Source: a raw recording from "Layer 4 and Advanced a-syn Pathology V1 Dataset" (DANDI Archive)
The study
Alpha-synuclein preformed fibrils, which seed Lewy-like aggregates, were injected into mouse primary visual cortex (V1), and neuronal calcium was imaged there in vivo months later. Layer 4 was followed at 3-6 months in Scnn1a-Cre:GCaMP8s mice; other mice were imaged at an advanced stage.

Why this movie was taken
It is one of many runs collected to follow V1 activity, not chosen for its content. It is a spontaneous run, 5 months after injection, in a live mouse; the file does not say whether it received fibrils or was a control. Two-photon imaging of GCaMP8s, mainly in layer 4 excitatory neurons; it brightens when they fire and does not label aggregates. Left: fluorescence, fixed contrast. Right: same field, rise above each pixel's 30th percentile in this clip, black 0% to white +70%; fine speckle is noise, embossed edges are tissue motion. The clip runs 0-59.6 s in 150 frames, 0.4 s apart, each averaging 4 raw frames (10 per second), so fast events are blurred. It is an excerpt (raw frames 2192-2791 of 3000), rigidly aligned and smoothed; bleaching is uncorrected. Scale not recorded.

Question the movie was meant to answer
Which cells, if any, change in calcium signal during a spontaneous run, when, and how are changes distributed in space and time?

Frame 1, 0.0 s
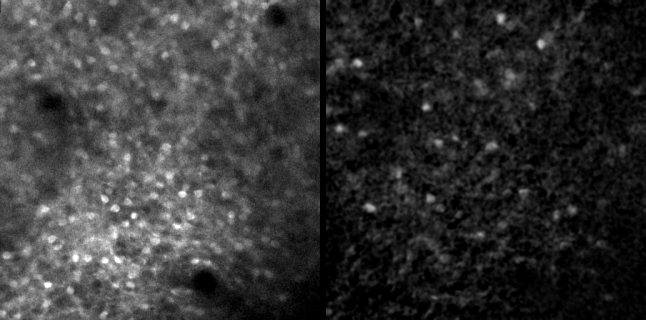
The tissue is visual cortex in a live mouse, where mainly layer 4 excitatory neurons carry GCaMP8s. These cells normally receive visual input from the thalamus, excite one another, and pass activity on to other layers, while inhibition limits how many fire together. Each spike opens voltage-gated calcium channels, and the calcium that enters binds GCaMP8s and brightens the cell until it is pumped out or buffered. Small round somata sit in a haze of labelled dendrites and axons, and the sharp dark gaps are probably blood vessels, which lack the indicator. The run asks which neurons fire spontaneously. Alpha-synuclein aggregates could shift that balance by disturbing synapses, but nothing here shows aggregates or tells us whether this mouse received fibrils.

At this moment the network is sparsely active. Roughly fifteen to twenty compact, soma-sized sites stand clearly above their own low level, scattered among quiet neighbours rather than joined in a cluster or wave, so these cells have probably fired just before or during this frame. Most of the brightest somata in the dense patch show little rise, so their brightness probably reflects more indicator, higher resting calcium or better optical access rather than current firing. The surrounding neuropil shows no broad rise, arguing against a population-wide burst now.

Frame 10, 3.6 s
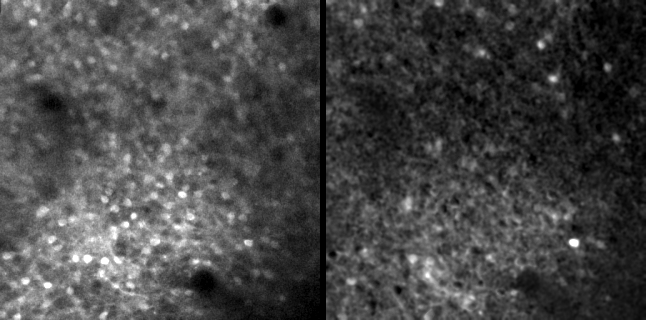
Small sets of neurons fire in overlapping bouts, and then the neuropil takes in calcium, most strongly in the dense patch. Around 1.6 s several scattered somata brighten within one or two frames, including two neighbours in the upper right and a few in the dense patch, while the tissue between them also rises. This fits brief shared excitatory drive recruiting a minority of cells. The two upper-right cells are strong at 2.4 s and weaken by 3.6 s; GCaMP8s usually decays faster than this, so they probably kept spiking before calcium was cleared.

At 3.6 s the dense patch shows a broad, mottled rise and a soma to the right of the lower vessel brightens sharply. The habitually bright somata stay in place and keep their contrast, so activity in dendrites and axons probably explains most of the rise. Some somata look like dark holes because they rise less, about 16%, than the neuropil around them, about 20%. Embossed edges show that the tissue moved, but only by about a twentieth of a soma's width. A small depth shift is not excluded, yet the sharp single-cell rise most likely reflects firing.

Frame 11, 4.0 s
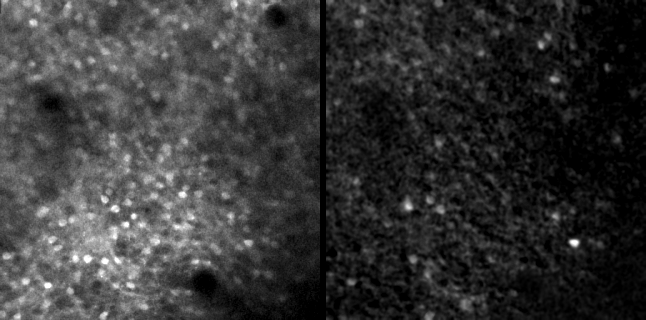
The neuropil activity drains away, leaving a small set of active neurons. Within 0.4 s the diffuse rise across the dense patch falls by more than half, about as fast as dendrites and axons would clear calcium once synaptic drive stops. The habitually bright somata look the same before, during and after, which argues against refocusing as the main cause. Faint embossing persists, so the slight displacement has not yet reversed.

The soma to the right of the lower vessel stays strongly raised as its surroundings fall, which supports firing of its own. One patch soma is raised in both frames, consistent with continued spiking or calcium still being cleared. Close by in the upper left part of the patch, a neighbour that was quiet at 3.6 s now brightens in place, so it has probably just begun to fire. The upper-right cells remain weakly raised, so activity stays sparse and scattered.

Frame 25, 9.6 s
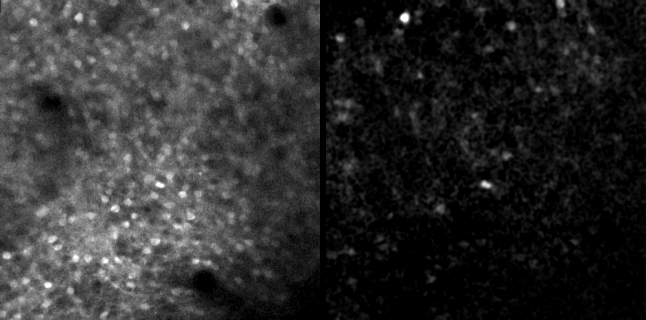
Firing stays sparse, but the active cells turn over. The soma right of the lower vessel falls by more than half from 4.0 to 4.8 s, as expected of calcium clearance once spiking slows. The two neighbours in the upper left of the patch stay weakly raised until about 6.8 s, then fade. By 7.6 s a soma in the upper patch has brightened. At 8.0 s one near the top edge starts to rise, becoming the brightest cell in the field by 8.4 s while another near the top joins it for about two seconds. The upper-patch and brightest top-edge somata remain raised at 9.6 s while the cells around them stay quiet, so repeated spiking probably sustains their calcium, and the separate onsets suggest distinct drive rather than one shared burst.

At 6.0 s a rise of about a tenth spans nearly the whole field and is gone by 6.8 s. The bright somata stay in place and rise with it, so brief shared synaptic input is plausible; embossing in the lower left shows a slight movement at the same time. A weaker haze fills the upper field at 9.6 s.

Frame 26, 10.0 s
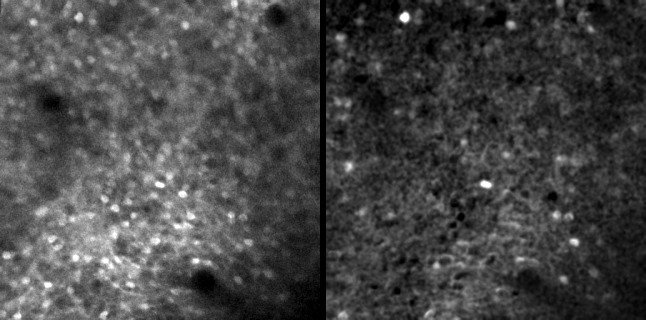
The neuropil becomes active again across the cortex imaged here. Within 0.4 s a rise of about 13% spreads over nearly the whole field, as expected if labelled dendrites and axons took in calcium during shared synaptic drive. Dark soma-sized spots in the dense patch are mostly cells that rise less, about 14%, than the neuropil around them, about 18%; almost none falls below its own low level, and the bright somata keep their contrast. Embossed edges show a slight movement of a few hundredths of a soma's width, too small to produce the rise by itself. In other work, locomotion about doubled layer 4 excitatory activity during gratings, whereas excitatory neurons responded little to it in darkness (PMC5030095), so a behavioural cause is possible but unproven.

The upper-patch and top-edge somata stay strong in place, so their firing probably continues. Several somata along the patch's right margin and one near the left edge brighten. One, right of the lower vessel, is the same cell that brightened at 3.6 s, so it has probably begun a second bout.

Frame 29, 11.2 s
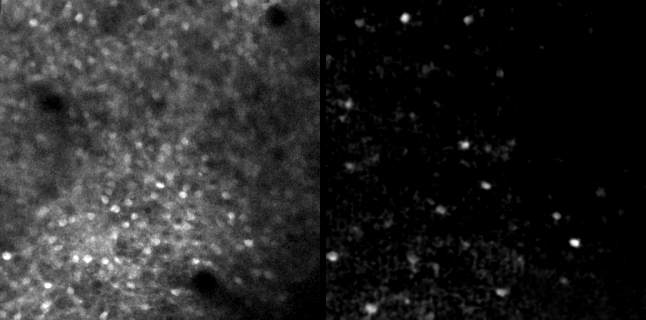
The shared neuropil activity subsides, leaving a sparse, changing set of active neurons. A weaker haze persists at 10.8 s, strongest at the bottom of the patch, then nearly vanishes by 11.2 s except for faint mottling there. This gradual, uneven fall fits calcium clearing from dendrites and axons, while the bright somata stay in place.

The soma above and to the right of the lower vessel peaks at 10.8 s and stays strong as the haze goes, supporting its own sustained firing. The upper-patch and top-edge somata weaken, consistent with slowing spiking and calcium clearance. A soma at the top of the patch strengthens by 10.8 s and persists, while one below and to the left of the lower vessel flares at 10.8 s and falls by about half within 0.4 s, as a short burst would. By 11.2 s, other scattered somata have risen, including one at the left edge and another near the top, so different neurons join as the shared drive probably wanes.

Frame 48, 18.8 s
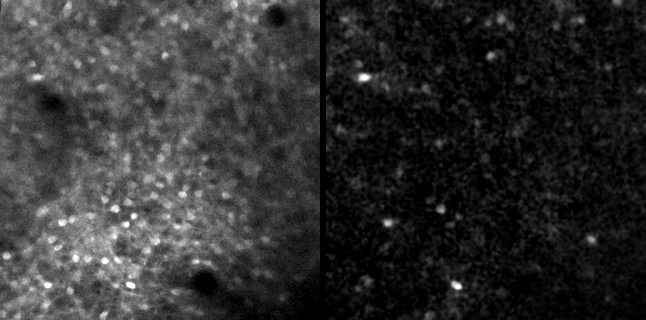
The active set turns over almost completely, with each neuron firing on its own schedule while the tissue stays comparatively still. The cells active at 11.2 s, including the one right of the lower vessel and those in the upper patch, mostly fade by 15 s. An upper-field soma then brightens at 12.4 s and stays weakly raised to 18.8 s. A mid-patch soma is strong from 13.6 to 15.2 s and then declines over several seconds, slower than one GCaMP8s transient, so tapering spiking probably continued. The soma just left of the lower vessel, already raised at 11.2 s, flares again at 15.2 s, as repeated bursts would.

The soma above the left vessel rises weakly by 15.2 s and is strong from 16.4 to 18.8 s, suggesting sustained drive. By 18.8 s a left-patch and a lower-patch soma are also strong.

The faint field-wide haze at 15.2 s could be weak shared input to the neuropil, but it recruits no coordinated burst of somata.

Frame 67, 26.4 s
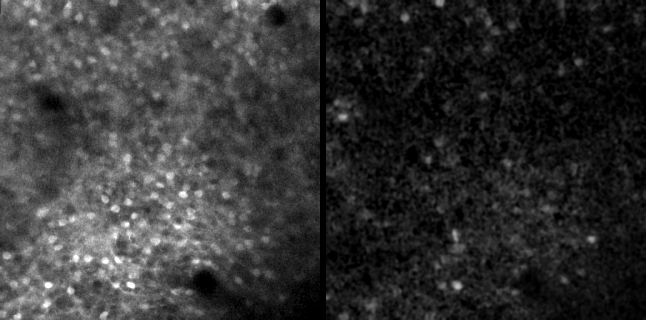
The network returns to sparse firing, broken by two spells of shared neuropil activity, and some neurons drop out as others become active again. The soma above the left vessel, strong at 18.8 s, dims by 20.0 s and remains faintly raised through 22.4 s, so its sustained drive probably tapers rather than stopping at once. The left-patch soma has already faded by 20.0 s, as calcium is cleared after a burst.

At 21.2 s a haze fills much of the patch and left field and collapses by 21.6 s; a gentler one builds from 22.8 to 23.6 s, mainly in the lower half. Bright somata keep their places and contrast through both, so shared synaptic input to the neuropil is the likelier cause.

A soma just below the lower vessel flares from 21.2 to 22.4 s, fades, and gives a weaker flare at 25.2 s, as separate bursts would. An upper-patch soma is strong at 23.2–24.0 s and weak by 25.2 s, while one near the top edge is raised from 22.8 s through 26.0 s. By 26.4 s the lower-patch soma from 18.8 s brightens again in place, probably with a new burst, while a left-edge pair also rises.

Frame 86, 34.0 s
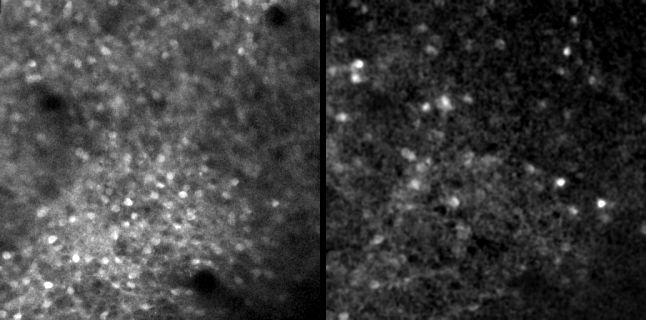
The network passes through four shared neuropil rises, at about 27.6, 28.8, 31.2 and 34.0 s, with different neurons active around each. At 27.6 s a haze covers most of the field, and an upper-patch pair, a mid-patch soma and an upper-field soma brighten, suggesting shared synaptic drive to neuropil and a few cells. Firing then turns over: a soma just below the lower vessel is strong from 28.0 to 31.6 s, one at the patch's right margin from 28.8 to 30.4 s, one at the lower left edge from 29.6 to 31.6 s, and a pair at the patch's upper left at 31.6 s. The 31.2 s rise begins in the upper field at 30.8 s while the patch is still quiet.

By 32.8 s the neuropil is almost silent and even the active somata are weak, though the bright somata hold their contrast. Before the neuropil returns, two somata right of the patch strengthen against the quiet background, at 33.2–33.6 s, so they were probably firing on their own drive. These are different cells from the one nearer the lower vessel that fired around 10 s. At 34.0 s the haze returns, and a pair above the left vessel and a pair in the upper field are strong.

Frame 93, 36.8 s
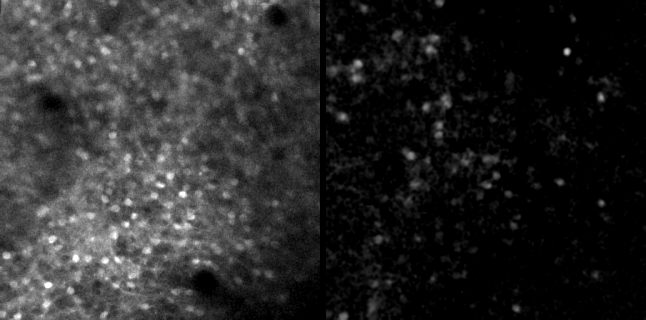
The shared rise peaks just after 34.0 s and then gives way to sparse firing with partial turnover. A haze fills most of the field until 34.8 s and thins by 35.2 s, while the bright somata hold their places and contrast, so synaptic drive to the neuropil probably accounts for most of it.

The pair above the left vessel and the pair in the upper field stay strong until 34.8 s, then fade unevenly to weaker levels, as expected if spiking tapered cell by cell. The soma farther right of the patch dims over more than two seconds, whereas its neighbour weakens from 34.4 s but stays raised until about 36.4 s. These slow, staggered declines outlast a single GCaMP8s transient and fit continued spiking.

By 36.0 s a right-edge soma and a vertical pair just above the patch have joined. A soma below the lower vessel flares at 36.4 s during another brief haze. At 36.8 s the neuropil is quiet again, but an upper-right soma remains strong; it has been raised throughout the interval, so its firing probably did not depend on either haze.

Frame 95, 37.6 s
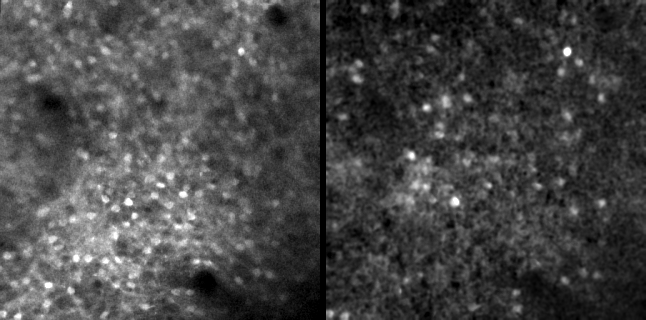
The neuropil takes in calcium again within a second of falling quiet, and a few neurons fire strongly as it does. The haze starts by 37.2 s, most clearly in the upper-left patch and the tissue just above it, and covers most of the field by 37.6 s. The bright somata hold their positions and rise by about the same fraction as the neuropil, roughly 16%, so shared synaptic drive probably explains most of this rise, although light from neuropil above and below each soma will add to its apparent rise.

The upper-right soma, already active before the haze, strengthens in place, and two neighbours rise weakly beside it. A mid-patch soma, quiet at 36.8 s, climbs over both steps to become one of the strongest, partly because the shared rise adds to its own. The soma at the patch's upper-left margin also strengthens, with diffuse signal below it that could be local dendrites and axons. Most other somata rise little beyond their surroundings, so the drive probably recruits only a minority.

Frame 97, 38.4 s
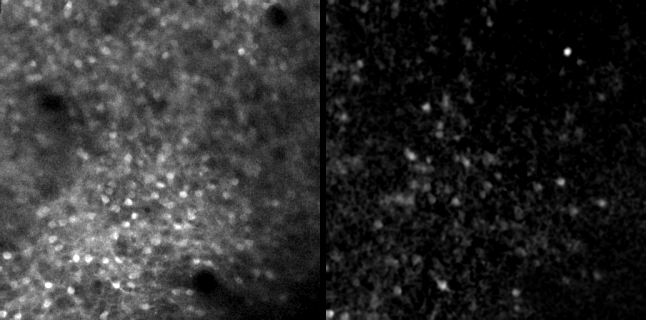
The shared neuropil activity ends within about 0.8 s while a few neurons keep their own timing. The haze thins by 38.0 s and collapses by 38.4 s, most completely in the upper right, as expected if synaptic drive stops and dendrites and axons clear calcium. The bright patch somata keep their contrast throughout, so the fall does not need a change of focus.

The mid-patch soma looks weaker by 38.4 s, but mostly because the haze around it has gone; it stays about 25% above its surroundings, so its own spiking probably continues. The upper-right soma also stays strong in place as its neighbours fade, independently of the shared drive. A lower-left soma flares at 38.0 s and weakens within 0.4 s, as a short burst would. By 38.4 s a soma at the patch's right margin has strengthened, and one in the lower patch has risen over two frames, consistent with new firing.

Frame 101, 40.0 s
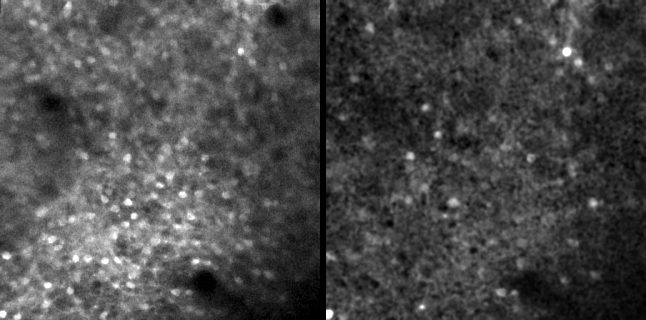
The neuropil falls to its low level and then recovers within about a second, probably as shared synaptic drive returns. By 38.8 s most of the field, especially the upper right, is quiet. A haze returns mainly in the lower half at 39.2 s and covers nearly the whole field by 40.0 s, one of the strongest rises so far. The gradient at 39.2 s is smooth, and each frame averages four scans, so scan timing explains little of it; the lower tissue probably received the drive earlier or more strongly. The bright somata keep their contrast from low to peak, so refocusing is not needed.

The upper-right soma stays strong through both phases, supporting sustained spiking of its own. As the haze builds, its neighbour brightens and a streak appears above it, perhaps local dendrites and axons taking in calcium. A bottom-left corner soma, already raised, strengthens at 39.2 s, and a pair just left of the lower vessel flares at 39.6 s, then weakens. The lower-patch soma seen at 38.4 s fades over two frames, as after a short bout.

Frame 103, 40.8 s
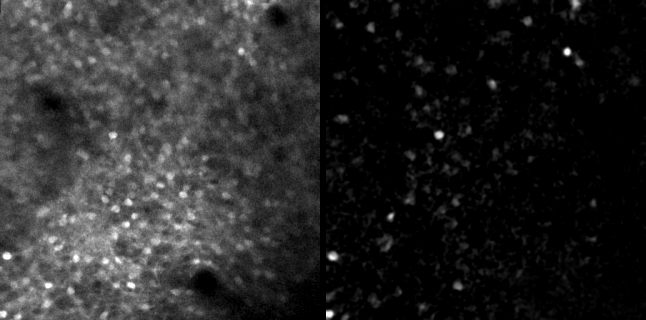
The shared neuropil activity ends again, and a few neurons strengthen as it does. The haze thins by 40.4 s, least in the upper left, and is almost gone by 40.8 s. GCaMP8s clearance after synaptic drive stops could account for this, because the bright somata stay in place with nearly unchanged contrast.

The soma at the top of the patch's upper-left margin brightens over both steps against this falling background, and a left-edge soma also strengthens, so both probably keep spiking after the shared drive wanes. A left-patch soma appears at 40.4 s and weakens slightly, and an upper-field soma begins to rise by 40.8 s. The upper-right and bottom-left corner somata stay strong, while the former's neighbour and the streak above it fade, consistent with calcium clearance. The pair left of the lower vessel is already weak by 40.4 s, as after short bursts. A lower-patch soma emerges only at 40.8 s, probably with a burst of its own.

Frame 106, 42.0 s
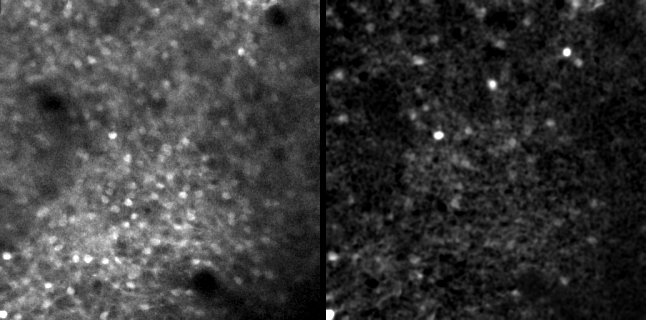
The neuropil falls to another low and recovers within about 0.8 s, probably as shared synaptic drive returns. At 41.2 s most of the field, especially the right side, is quiet. A faint haze returns by 41.6 s, least in the upper left, and covers nearly the whole field by 42.0 s. The tissue moves slightly at 41.6 s, by less than a tenth of a soma's width, and bright somata lose a few percent of their contrast around then, so movement may add a little to these swings but does not hide the cells.

An upper-field soma is weakly raised at 40.8 s and strong by 42.0 s, consistent with accumulating spikes. The upper-left margin and upper-right somata dip with the field, then strengthen in place, and the bottom-left corner soma stays strong, so all three probably keep spiking. The left-patch soma fades by 41.2 s, as after a burst. The lower-patch soma is down then too, within 0.4 s, so a brief burst is likely.

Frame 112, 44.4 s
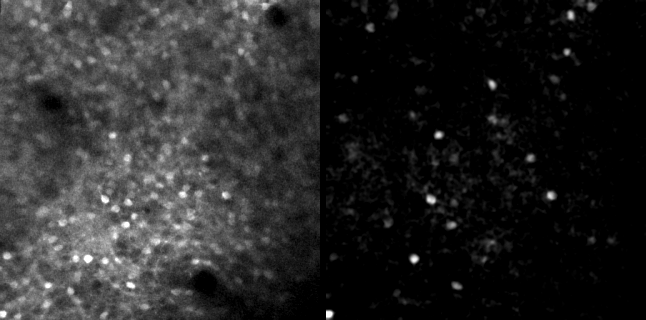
The active set turns over around another brief neuropil rise. The haze drains by 42.8 s, starts again in the lower half at 43.2 s, fills nearly the whole field at 43.6 s and is almost gone by 44.4 s. Recent peaks have come about two seconds apart, so recurring synaptic drive is plausible, though four peaks are too few to establish a rhythm. The tissue shifts slightly at 43.6 s, by less than a tenth of a soma's width, but the bright somata keep their contrast, so movement contributes little.

A lower-left soma and one at the patch's right margin brighten at the peak and remain strong as the haze collapses, so the shared drive probably recruited them to spike. A different left-patch soma from the one seen at 40.4 s appears then too but keeps strengthening to 44.4 s, whereas a mid-patch neighbour peaks around 42.8–43.2 s and fades. Somata near the upper-right edge join only at 44.0 s. Meanwhile the long-active upper-left margin, upper-field and upper-right somata weaken in place, probably as spiking tapers.

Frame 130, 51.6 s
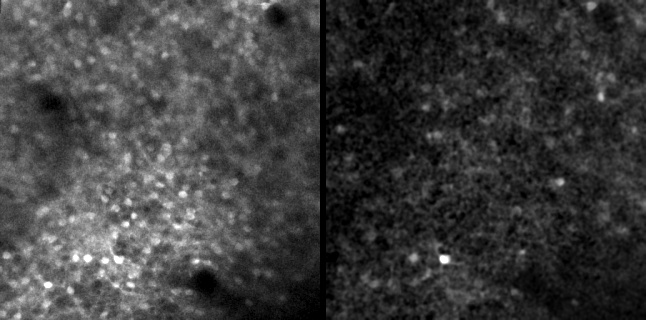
Most of the 44.4 s group drops out while the neuropil is quiet, then shared activity returns with different cells. The field is at one of its lowest levels by 45.6 s, with bright somata keeping their contrast, so synaptic drive has probably waned. The left-patch soma remains raised then but is lost by 46.8 s. The upper-left margin and bottom-left corner somata fade more gradually, as if spiking tapered. An upper-field soma is active around 46.4–47.6 s and one at the patch's upper right around 49.2 s.

A weak haze in the upper field at 48.0 s becomes nearly field-wide by 49.2 s, collapses by 50.4 s and is stronger at 51.6 s, this time most along the right edge. The region that leads or dominates therefore changes from one rise to the next.

A lower-patch soma is strong at 49.2 s, weak at 50.4 s and raised again by 50.8 s, before the next haze builds, so it was probably already spiking; a fine process, probably a dendrite, is visible beside it. During the 51.6 s rise a soma near the patch's right margin strengthens, and an upper-right soma appears abruptly at 51.2 s.

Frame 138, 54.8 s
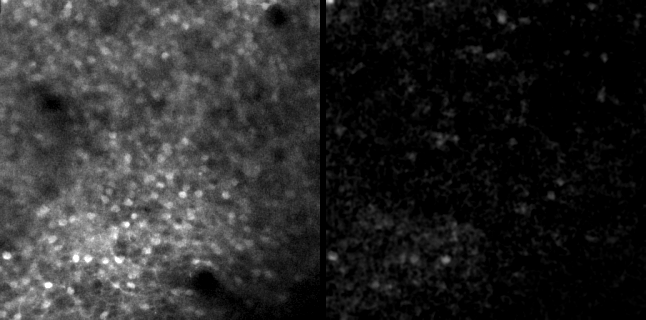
A few neurons keep spiking as the shared drive subsides, then most of them fall quiet almost together. The neuropil haze thins by 52.4 s, partly returns, first in the upper right and across the right side by 54.0 s, and then wanes. The lower-patch soma stays strong in place, peaking at 52.8 s and holding through 53.6 s, which favours sustained spiking. The soma right of the patch's margin also persists and peaks at 53.6 s, while a lower-left soma is weakly raised over the same period. A soma in the right mid-field flares at 52.8 s and weakens by 53.2 s, as a short burst would.

By 54.4 s these three sustained somata have all weakened. Ordinary clearance after spiking stops fits this speed, and a shared loss of drive is possible. An upper-right soma active since 51.2 s only weakens, so the loss is not general. At 54.8 s the upper and right fields fall quiet while a faint haze remains in the lower-left patch. The bright somata look unchanged, so local synaptic input could sustain it.

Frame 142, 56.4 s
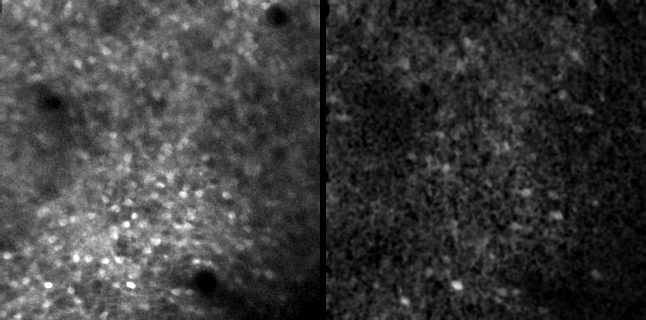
The network passes through about a second of quiet, then neuropil activity probably returns just as the tissue moves. The lower-left haze left at 54.8 s drains by 55.2 s, leaving only scattered weak somata. During the lull, a soma near the patch's upper-left margin rises weakly, strongest at 55.6 s, and fades by 56.4 s as the neuropil rises. Its timing opposes the shared signal, so it probably fired a short bout of its own.

At 56.0 s edges across the patch become embossed as the tissue moves by about a twentieth of a soma's width, and by 56.4 s a haze covers most of the field, a little stronger above the patch. The displacement has largely reversed by then and the bright somata keep their contrast, so synaptic drive probably explains most of the haze; its timing just after movement would fit arousal, which was not recorded.

A lower-patch soma brightens sharply at 56.4 s, and one near the bottom edge and several along the right margin also stand out. They were probably recruited by the shared drive, although a small depth shift could mimic the weaker ones.

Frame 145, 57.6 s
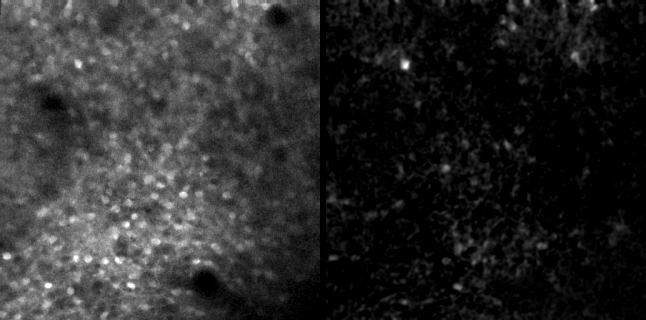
The shared neuropil activity collapses, while one neuron strengthens against it. The haze persists at 56.8 s, drains first around the left vessel by 57.2 s and almost everywhere by 57.6 s. Ending synaptic drive and calcium clearance could explain much of this. The tissue also stretches slightly, moving more on the right than on the left, and a few patch somata dim as bright-soma contrast drops by several percent, so movement probably adds some of the unevenness.

A soma above and to the right of the left vessel, a different cell from the one active there around 16–20 s, becomes strong at 56.8 s, dips slightly, and peaks at 57.6 s as its surroundings go dark, so renewed spiking is likely. Two upper-patch somata peak at 56.8 s and fade in place, consistent with short bursts. The lower-patch soma strengthens further at 56.8 s, then declines over two steps, making firing likely. One right-margin soma is lost by 56.8 s, whereas another peaks then and fades over about a second, so brief firing suits at least the second. A one-frame flare above the lower vessel at 57.2 s and faint activity near the upper-right edge could be local input or residual movement.

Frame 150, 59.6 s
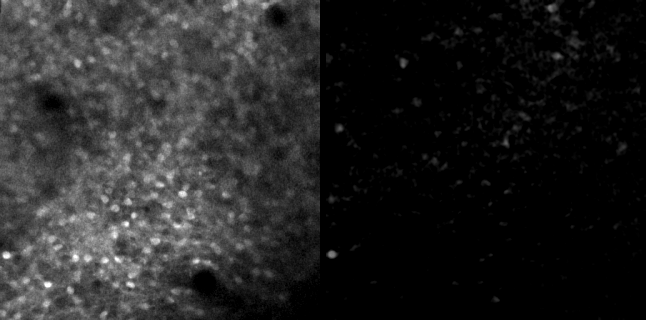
The network ends the clip in a quiet, sparsely firing state, with a few neurons keeping separate schedules. The soma above and to the right of the left vessel stays strong through 58.0 s, then fades over about a second while holding its place, which supports the renewed spiking inferred at 57.6 s and suggests that it tapers. A soma near the left edge, below that vessel, appears abruptly at 58.0 s just as the surrounding neuropil falls quiet, so it probably fired its own burst; its calcium peaks at 58.0–58.4 s and declines to a weak level by 59.6 s. Lower on that edge, an always-bright soma rises at 58.0 s and strengthens toward the end, consistent with continued spiking.

The neuropil rises only faintly at 58.4–58.8 s, sinks at 59.2 s and recovers slightly in the upper right by 59.6 s. Weak synaptic input could explain this, but bright-soma contrast runs about a tenth below normal, so small focal shifts remain possible. A few weak upper-right and right-edge sites emerge at 59.2 s without forming a coordinated burst.

